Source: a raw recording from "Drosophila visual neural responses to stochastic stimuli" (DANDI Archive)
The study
The authors alter ion channel expression in single cell types of the fly's motion-detection circuit and ask how the timing of excitatory and inhibitory inputs bears on the speed tuning of T4 (light edges) and T5 (dark edges) cells.

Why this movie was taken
It is one of many recordings; by its label (T4T5_GC6f_Mi1_IsolatedBars) a genetic control, Mi1 driver with no manipulation. Optic lobe of a living female, two-photon, 930 nm. T4 and T5 express GCaMP6f, brighter when calcium rises. Left: fluorescence, fixed contrast. Right: dF/F against each pixel's 25th percentile in the clip, -100% (black) to +926% (white). The session included isolated bars, but what was shown in this clip, and when, is not stored. It covers 0 to 59.69 s, the first 780 of 12762 raw frames, 4 averaged per frame (about 0.31 s, assuming 13 Hz; the series header says 3 Hz). Frames are already motion-corrected: 492 raw frames were moved back by over 8 px, leaving black margins and jumps, and edge signals may be artefacts. Stripes or uniform flicker are probably stray stimulus light. Scale not recorded; the view may be rotated or mirrored. Nobody chose the clip; it may be uneventful.

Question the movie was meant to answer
How does calcium in T4 and T5 cells change over time during visual stimulation in an unmanipulated control?

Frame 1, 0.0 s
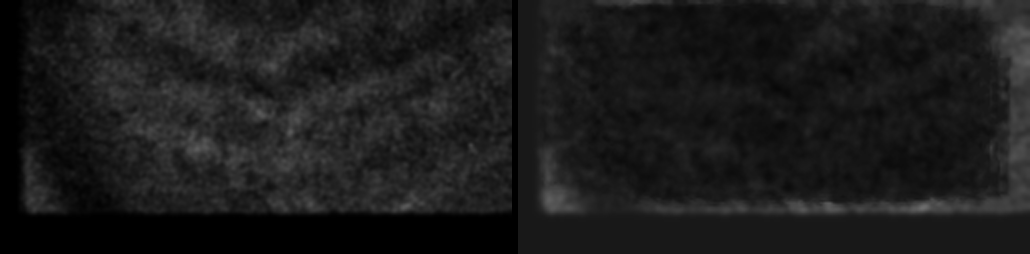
T4 and T5 cells are the fly's first direction-selective neurons. From other work, T4 dendrites in the medulla compare light-edge signals from neighbouring points of the eye, and T5 dendrites in the lobula do the same for dark edges. Excitation and inhibition arrive at slightly offset positions and times, so motion in the preferred direction depolarises the cell and opens voltage-gated calcium channels, while opposite motion is suppressed. Axons of both types end in the lobula plate, sorted into four layers by preferred direction. Mi1 supplies T4 with fast light-increment excitation; here it is unmanipulated, so timing should be normal. GCaMP6f reports the resulting calcium, smoothed over a few hundred milliseconds.

The labelled neurites form dim, bent bands of neuropil separated by a darker V-shaped strip, probably layered lobula plate terminals, although the frame alone cannot identify the neuropil. Most cells appear to be at resting calcium: dF/F is low and even across the tissue, with no bar-like group of active columns, and the neurites are visible through baseline indicator fluorescence. The raised dF/F along the borders follows the motion-correction margins, so I would not read it as activity. Whether a stimulus is on now is unknown.

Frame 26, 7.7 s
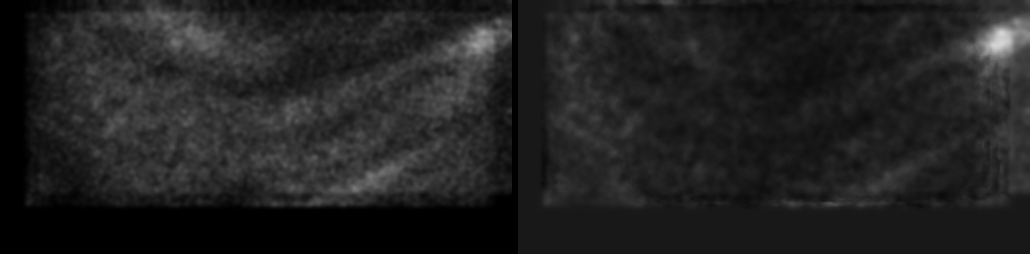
Most T4/T5 neurites stay near rest for about seven seconds, then one compact group far along one arm raises calcium strongly. Neurites in the innermost band, inside the dark strip, look bright from the second frame onward and brightest near 3.1 s, but their dF/F stays modest and fluctuates as the tissue shifts and blurs. This is probably mostly resting indicator in a well-labelled band, with at most a weak response. A faint patch across the dark strip at 5.2 s is no better supported. From 7.4 s, neurites at the far end of the opposite arm brighten, and by 7.7 s their raw fluorescence is about twice its earlier level, with a weaker streak in an outer band.

If these are lobula plate layers, position along a band maps visual space and the band itself marks preferred direction. A few columns viewing one edge of the sampled scene are then probably being driven, by a stimulus that is not recorded here. The nearby margin inflates dF/F, but the rise in raw fluorescence makes a real response likely.

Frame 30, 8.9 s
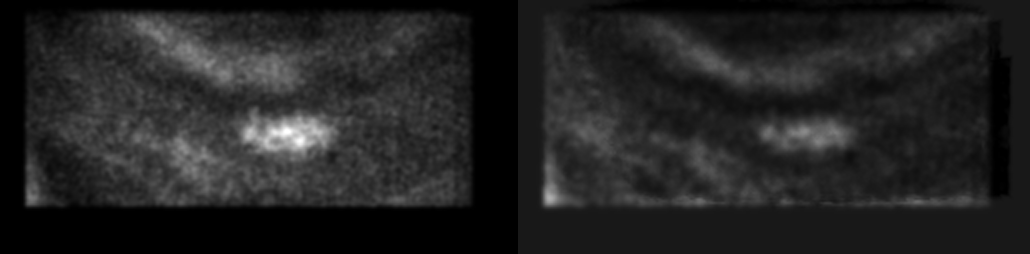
T4/T5 neurites at the bend of the band beside the dark strip are now strongly raising calcium, probably because excitation has reached neighbouring columns there. They brighten faintly at 8.0 s and strongly by 8.3 s, as one bright cluster with a weaker one beside it. By 8.9 s the active zone is a continuous, clumpy streak along the band, which would suit clustered axon terminals. The two clusters appear together, so this looks more like growing recruitment than a clear sweep in one direction.

Across the dark strip, neurites on one arm also rise by 8.0 s, and at 8.9 s a weaker signal follows the whole arc. If these bands are different lobula plate layers, cells with different preferred directions are active close together in time, as a brief bar or flash could cause.

The far-arm signal shrinks from 8.0 s, but the field shifts and its edge is cropped, so its decay is uncertain. The streak's changing shape and the broad arc may partly reflect axial movement.

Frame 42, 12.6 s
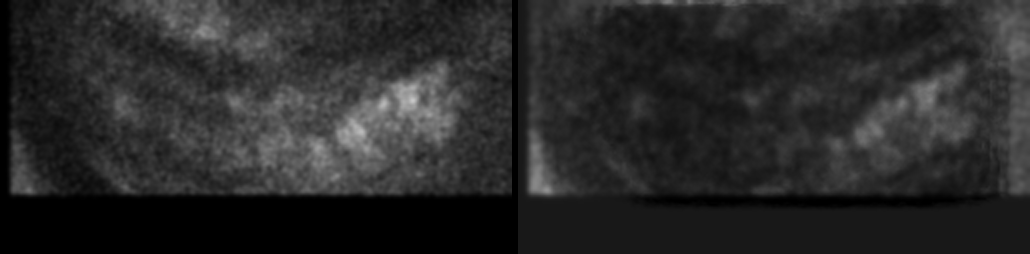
Calcium activity now runs as a wave along one T4/T5 band, after the local activity at the bend dies down. At the bend, the two clusters beside the dark strip stay strong to 9.8 s, joined by a clump on the first arm, and are nearly gone by 11.4 s, as calcium is probably pumped out with GCaMP6f lagging. Across the strip, the arc peaks later, near 9.8 s, and fades more slowly.

A new sequence then starts in a different place, the next band outward from the one holding those clusters. Neurites far along the first arm brighten at 10.8 s, a streak and then a strong patch nearer the bend at 11.1 to 11.4 s, a clumpy cluster at the bend by 12.0 s, and the opposite arm at 12.3 to 12.6 s. The peak advances steadily at one depth while the band beside the strip rises little, so refocusing is an unlikely cause. If position maps visual space and bands are layers, cells sharing one preferred direction are being excited column after column, probably by a moving edge. Five other control flies show a wave in the same order within about a second of this time, which points to the stimulus rather than to this fly's internal state.

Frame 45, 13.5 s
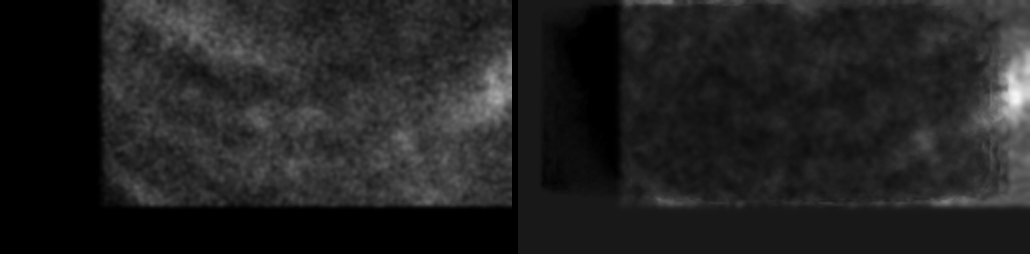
The calcium wave that began at 10.8 s continues along the same T4/T5 band, moving outward on the opposite arm while the neurites behind it return toward rest. The broad, clumpy patch on that arm at 12.6 s gives way to a cluster farther out at 12.9 s, then to one near the end of the visible arm by 13.2 s, so the whole passage from first arm to far end takes about 2.4 s. At 13.5 s that outer group is still raised but dimmer in raw fluorescence, and only one faint cluster remains behind it.

Two baseline clusters near the bend hardly move, so tissue drift alone does not explain the advance, and their own band, beside the dark strip, rises only weakly. This strengthens the idea that neighbouring columns of one direction-selective subtype are excited in turn, probably by a moving edge. Mid-arm calcium falls to about a quarter within a second, plausible for clearance plus GCaMP6f decay once excitation ends.

Raw fluorescence at the far end rises to three or four times its quiet level, so that response is real, although the margin probably inflates its dF/F further.

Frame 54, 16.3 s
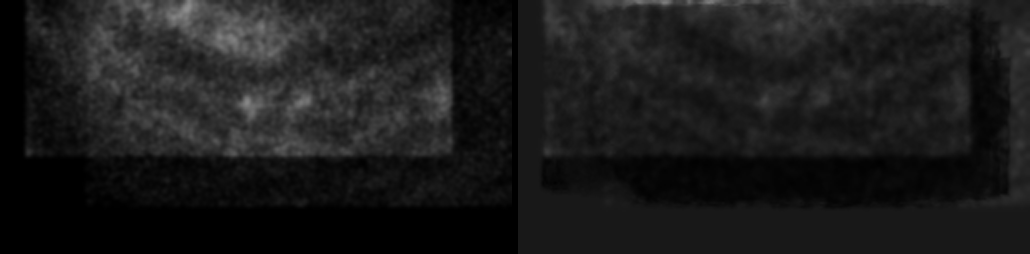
The calcium wave ends at the far arm, and the T4/T5 population settles back toward rest with no new group of columns recruited. The outermost neurites stay raised from 13.5 s through 14.8 s, weaken by 15.4 s and are nearly indistinguishable from their surroundings by 16.0 s. The dimming noted at 13.5 s was therefore not yet a lasting decay. These neurites stay active longer than the mid-arm group did, perhaps because excitation lingers in the columns where the edge or bar stopped, or because adjacent columns beyond the field are still active and move in and out of view.

The paired clusters near the bend, the inner band and fine streaks in the outer band sharpen at times between 14.2 and 15.4 s, but dF/F barely rises. This is probably resting indicator in neurites moving through focus, not a response. The far end is cropped at 16.3 s, so the decay rests on the earlier frames. Whether the stimulus has stopped is unknown.

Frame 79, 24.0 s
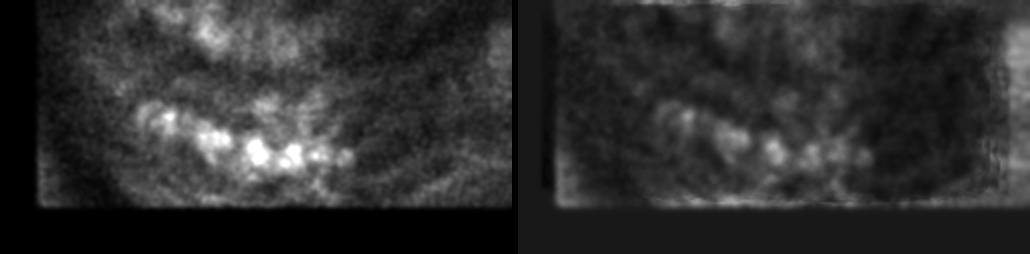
The T4/T5 population stays near rest for about six seconds, then a second calcium wave starts on the first arm and runs through the bend. From 17.5 to 22.8 s no group rises clearly; the inner band's changing brightness and sharpness come with little change in dF/F and probably reflect focus. At 23.1 s a short chain of clusters lights up far along the first arm. The peak is nearer the bend at 23.4 s, at its near side by 23.7 s and within the bend by 24.0 s, when the clusters behind it are still bright and the whole row looks active at once. Most of the opposite arm stays low.

The clusters probably are groups of axon terminals from neighbouring columns, lit in turn as an edge or bar crosses the scene, with GCaMP6f decay leaving a bright trail. The row lies just outside the paired baseline clusters, in the band that carried the first wave, and the front advances in the same order and at nearly the same speed. If bands are layers, the same direction-tuned subtype has been driven again. The paired clusters rise more weakly. The other control flies show this second wave at about the same time, so the stimulus probably repeats.

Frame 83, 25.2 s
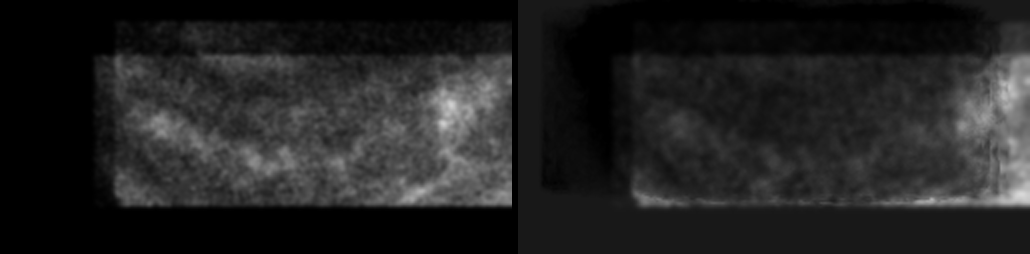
The second calcium wave moves on from the bend and crosses the opposite arm of the T4/T5 population, in the same order as the one from 10.8 to 13.5 s. The chain along the first arm weakens after 24.0 s, while the peak moves to neurites at the end of the bend by 24.3 s, to the opposite arm at 24.6 s, and to a cluster near its far end by 25.2 s. Bend to far end takes about a second, as before, which suggests a repeated stimulus, probably an edge crossing the scene in the same direction.

At 24.6 s two parallel bands are active together on the opposite arm: the one carrying the wave and the one beside the dark strip, which took little part in the first wave. If these are separate lobula plate layers, cells with different preferred directions respond to the same place. The second stimulus may therefore differ from the first, perhaps in contrast polarity or orientation, but that is a guess.

Blur at 24.3 and 24.9 s makes amplitudes unreliable, and the margin may inflate far-end dF/F, but clusters there also brighten in raw fluorescence.

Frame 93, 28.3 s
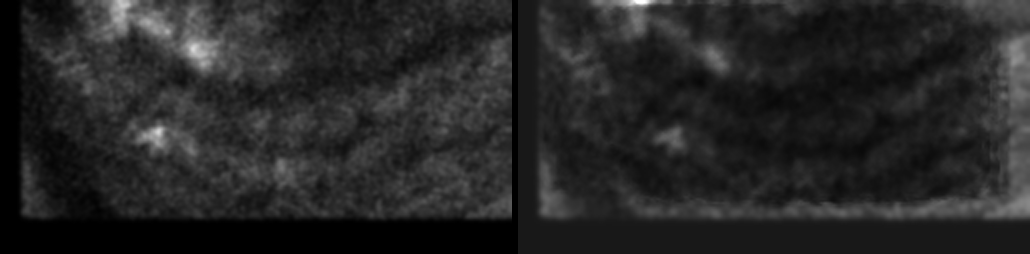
The second wave ends at the far arm, and within a few seconds T4/T5 neurites on the first arm raise calcium again. Neurites at the far end remain raised at 25.8 s, weaken over the next second and no longer stand out in raw fluorescence by 27.7 s. This resembles the slow end of the first wave, although the margin still inflates dF/F there.

By 28.3 s, two separate groups on the first arm are active: clumps along the inner band, and a compact cluster across the dark strip in an outer band. The inner band was already bright from 25.8 to 26.8 s, but with little dF/F rise, so that was probably resting indicator in focus. The outer cluster's rise is local while most of the bend and opposite arm stay low, which fits a few columns being excited, probably by a new bar or edge. If the bands are lobula plate layers, cells with different preferred directions are responding together. Sharper focus at 28.3 s may exaggerate both, and a third sweep is not yet established.

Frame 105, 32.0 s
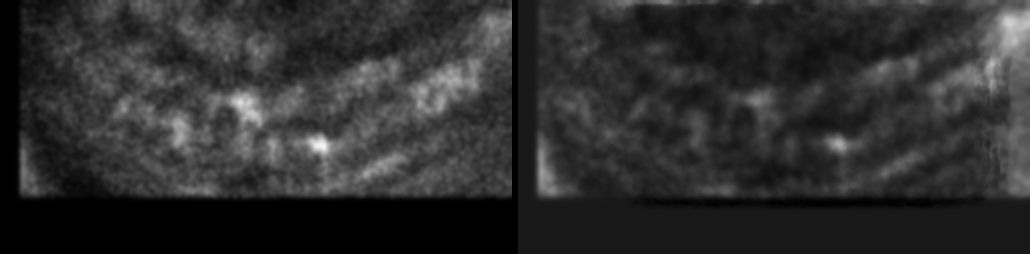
T4/T5 calcium activity drifts from the first arm to the bend and then the opposite arm, but in scattered groups across several bands, unlike the two earlier waves. The compact outer cluster on the first arm fades by 28.9 s, while raised signal in the inner band extends toward the bend through 30.2 s. Neurites in an outer band at the bend brighten between 29.8 and 30.8 s, and several parallel bands on the opposite arm rise at 31.4 to 32.0 s. No single front advances along one band, so this is probably not a third wave of the same kind; a slower or differently oriented stimulus, such as motion across the other axis of the eye, could do it.

A compact spot at the bend is already bright at 31.7 s, when the tissue is slightly softer, and peaks at 32.0 s, which favours a brief local calcium entry over refocusing. Bend and opposite arm are now active together, in several bands. If these are layers, cells with different preferred directions are being driven. Blur at 29.5 s and sharper focus at 32.0 s make the order and weaker streaks uncertain.

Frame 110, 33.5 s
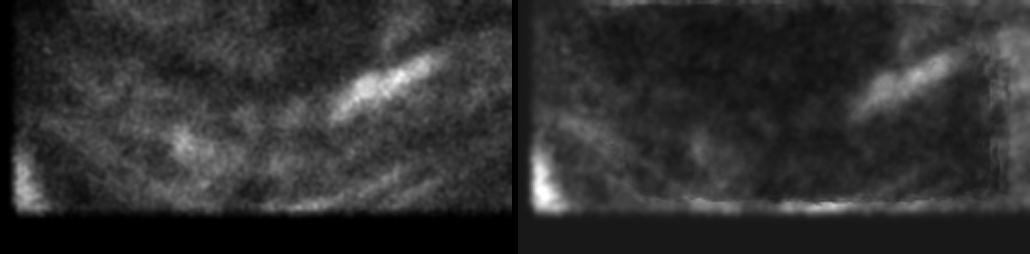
T4/T5 activity leaves the bend and gathers in the band bordering the dark strip on the opposite arm, where it begins to travel inward, probably because an edge has entered at that side of the scene. The clump and compact spot at the bend fade from 32.3 s, and the spot does not return when the tissue sharpens at 32.9 s, so its calcium rise was brief. By 32.9 s, neurites along nearly the whole strip-side band of that arm are raised, brightest at its two ends, with weaker streaks in outer bands. The strongest signal then shifts from near the far end to a dense, clumpy stretch of mid-arm neurites by 33.5 s, while the bend and outer bands are low.

This is the band that stayed nearly quiet during the first wave. If the bands are layers, a different direction-tuned subtype now dominates. The local rise suggests strong calcium entry into neighbouring terminals. The field and focus shift at 33.2 s, so the first steps of this advance are less certain than its position in depth.

The first arm's far corner is also bright, on and off from 31.1 s, but beside a margin.

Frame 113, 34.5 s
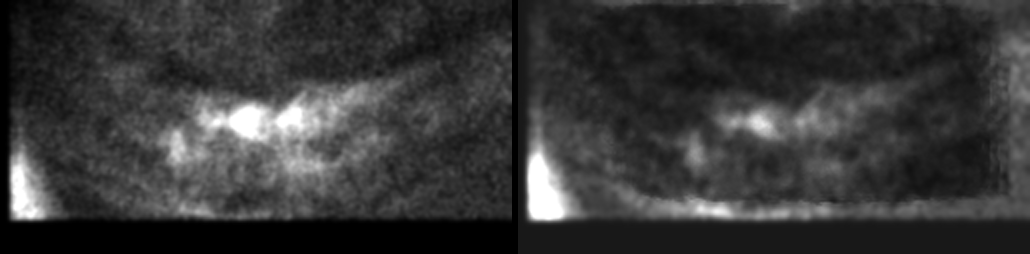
Calcium activity is now travelling along the strip-side T4/T5 band from the opposite arm back toward the bend, the reverse of the two clear waves and in the adjacent band. The mid-arm streak broadens at 33.8 s, strengthens at its bend-facing end by 34.2 s, and gives way by 34.5 s to two or three compact clusters at the bend, while neurites behind them dim. The baseline cluster beyond the bend stays nearly in place between 33.5 and 34.5 s, so drift alone cannot produce this advance, although blur at 33.8 s makes amplitudes unreliable.

Neighbouring columns are probably being excited in turn by an edge moving the opposite way. That the two directions use neighbouring bands is what lobula plate layers would predict: in other work, T4/T5 axons preferring front-to-back and back-to-front motion end in layers 1 and 2, side by side (PMC5582866). The null-direction subtype would then be held down by the inhibition that makes these cells selective. Which band is which layer cannot be told without knowing the orientation. Five other control flies show a reverse wave at about this time.

The first arm's far corner stays bright in raw fluorescence, perhaps a labelled structure entering the field; the margin makes its dF/F uninterpretable.

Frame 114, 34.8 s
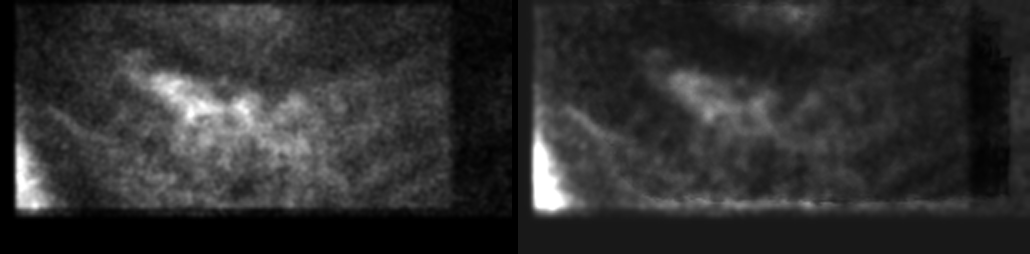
The reverse-direction calcium wave has passed into the first-arm side of the bend and reached T4/T5 neurites on the first arm. At 34.5 s the strongest signal was in compact clusters at the bend, with a weaker streak behind them on the opposite arm. By 34.8 s the bend clusters have lost about a third of their dF/F, the streak has more than halved, and a broad, clumpy stretch of first-arm neurites is raised in both raw fluorescence and dF/F. This fits excitation moving on to the next columns in the same strip-side band, and supports a sweep opposite to the two clear waves.

The graded fall behind the front is plausible for calcium clearance plus GCaMP6f decay. The field also shifts and the fine texture changes, so axial movement may exaggerate the dimming and add to the first-arm rise. A thin outer process also appears near the bright corner, perhaps a labelled neurite coming into focus rather than a response.

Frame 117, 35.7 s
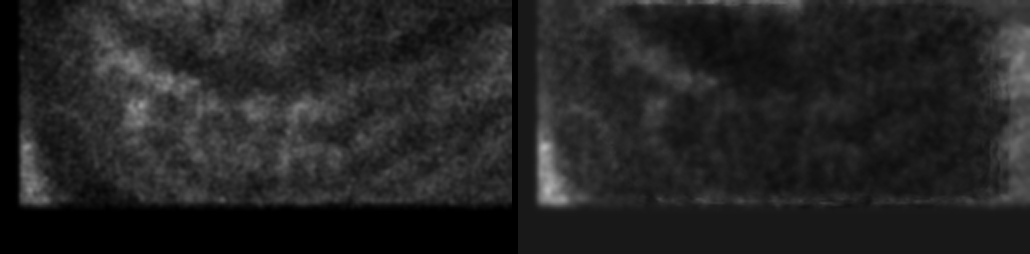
The reverse calcium wave reaches the outer part of the first arm, then collapses there. At 34.8 s, T4/T5 neurites from mid-arm to the bend were raised. By 35.1 s the peak lies farther out, and an outermost cluster that was only faint has become bright, while neurites nearer the bend dim. The paired baseline clusters barely move between these two sharp frames, so this is local calcium entry more than drift, and the outward step strengthens the reverse-sweep reading.

A blurred streak persists on the outer arm at 35.4 s, and by 35.7 s only weak remnants are left although fine texture has returned. Excitation has probably moved past these columns, letting calcium clear. The fall within about 0.6 s is plausible for GCaMP6f, but a changed focal plane may deepen it. These neurites do not linger as the far opposite arm did after the earlier waves.

High dF/F at the far opposite arm lies at a margin and is probably artefact.

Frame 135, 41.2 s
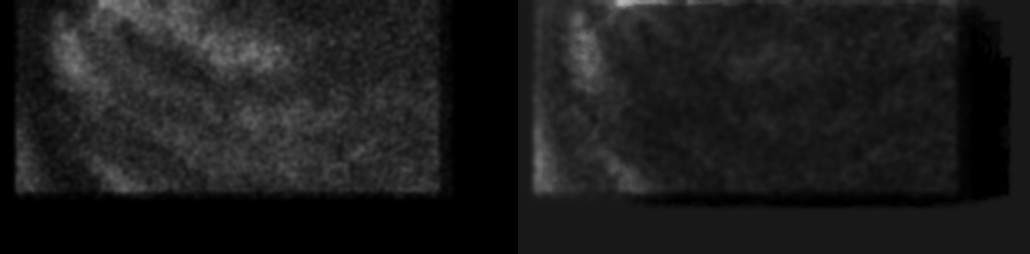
Most of the T4/T5 population returns to rest after the reverse sweep, while neurites at the far end of the opposite arm raise calcium locally. They form a compact patch by 36.6 s, when their raw fluorescence doubles within about 0.3 s, although the margin still inflates its dF/F. The patch weakens with blur, sharpens at 39.4 s and is still raised at 40.3 s. Repeated or lingering excitation of these columns is possible, but focus changes could also produce the fluctuations, and no wave connects the patch to the bend.

The inner band and paired clusters brighten and sharpen at different moments with little dF/F change, probably resting indicator moving through focus.

By 41.2 s neurites across the dark strip on the outer first arm are raised, with a weaker streak in an outer band. This may be a new group of columns responding, but the field has just shifted and the far arm is cropped, so a new sweep is not established.

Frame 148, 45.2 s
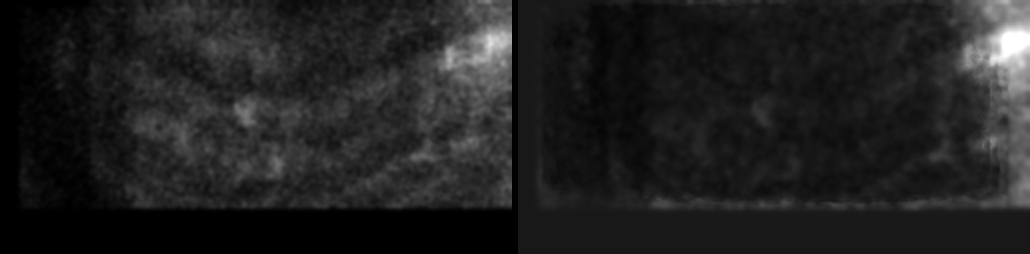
T4/T5 neurites on the outer first arm stay active for over three seconds, then those at the far end of the opposite arm raise calcium strongly, with no wave visible between them. The first-arm streak noted at 41.2 s changes shape with focus but is again compact and raised at 44.0 and 44.6 s. This favours a real response in a few columns, held longer than in the passing sweeps, perhaps by a stationary or repeated bar. Its loss by 45.2 s is uncertain because that side is only partly sampled.

The far end is mostly cropped, but at 42.8 s it comes into view and is raised about as much as at 40 s, so its weak activity may have continued. By 44.6 s it is lower. It climbs again at 44.9 s, and by 45.2 s neurites there are intensely bright in raw fluorescence while the paired clusters hardly move, so calcium entry is likelier than drift, although the margin inflates dF/F and focus may contribute. Excitation has probably reached columns viewing another part of the scene.

The inner band and paired clusters sharpen around 42.5 s with modest dF/F, probably resting indicator in focus.

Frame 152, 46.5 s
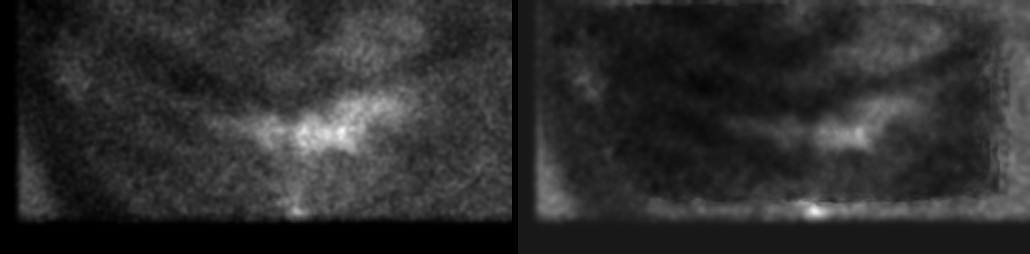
A second reverse calcium wave is running along the T4/T5 band beside the dark strip, from the far end of the opposite arm toward the bend, so the far-end activation at 45.2 s was its start. Raised neurites extend inward along the arm by 45.5 s, the peak is mid-arm by 46.2 s, and by 46.5 s a clumpy streak reaches the bend while the far end is much dimmer. Neighbouring columns are probably being excited in turn by an edge moving the same way as near 34 s. Band and direction match that wave, and other control flies show this one at about the same time.

At 46.2 s, streaks run across the layers at the position of the front, over the dark strip on one side and toward the outer edge on the other. They probably include axons or cell body fibres of the active cells: in other work, T4 and T5 cell body fibres penetrate all lobula plate strata without synapsing there (PMC6797552). Co-activation of another layer remains possible.

Blur at 45.8 s and a field shift afterward make amplitudes unreliable. The bright spot beyond the bend lies where one streak meets the margin, so it probably marks real fibres with inflated dF/F.

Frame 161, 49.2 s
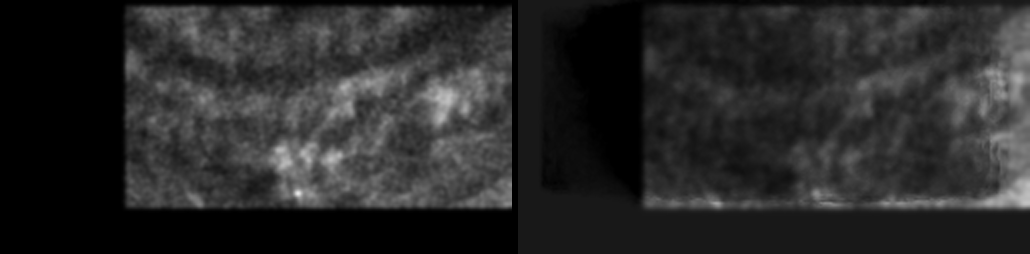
The second reverse calcium wave completes its run through the bend and onto the first arm, where T4/T5 neurites then return toward rest. Clumpy terminals spanning the bend peak at 46.8 s, and by 47.4 s the bend is dim while a streak along the first arm is strong. The passage from far end to first arm takes about 2.5 s, as it did near 34 s, strengthening the case for a repeated stimulus that excites neighbouring columns in turn. First-arm calcium falls to about half within 0.6 s of its peak, much as after the earlier reverse wave, but a weak remainder lasts to about 48.6 s.

At 46.8 s, thin processes run across the outer layers from the active band to the spot beyond the bend, probably axons or cell body fibres carrying the same response.

Clusters just outside the bend brighten from 48.0 to 49.2 s with modest dF/F, perhaps a weak response or resting indicator returning to focus. The clump on the opposite arm at 49.2 s could begin a new response, but the field has shifted and the margin is close.

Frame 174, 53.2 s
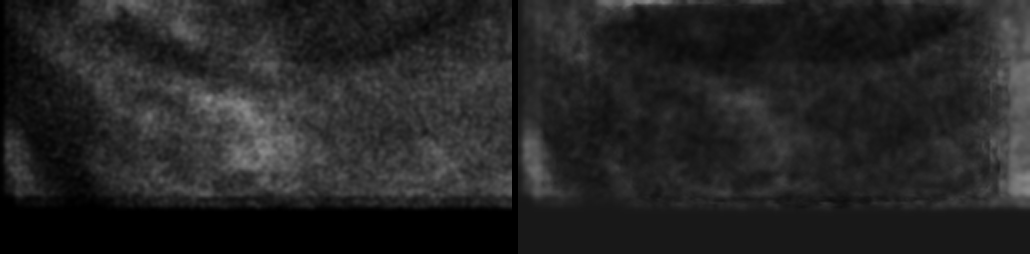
T4/T5 neurites at the far end of the opposite arm hold raised calcium for about two seconds without starting a wave, and neurites at the bend then begin to respond. The opposite-arm clump at 49.2 s loses its outline, but raw fluorescence at that end climbs until about 50.2 s, to roughly twice the field around it, and only then falls back by 52.0 s. The band beside the strip on that arm is modestly raised over the same time. The signal is local and near a margin, yet its slow rise and fall suggest real, sustained excitation of those columns. No front moves toward the bend.

A small group of neurites across the dark strip on the first-arm side is clearer at 50.5 s and low by 52.0 s; focus could explain this.

From 52.6 s, paired clusters at the bend and a group in the next band outward brighten together, and their dF/F at 52.6 and 52.9 s exceeds what refocusing gave them in the quiet periods. This is probably a real local response in two bands, although the field shifts strongly and the plane may have changed. The raised patch at the newly exposed first-arm edge at 53.2 s is uninterpretable. Whether a stimulus is on is unknown.

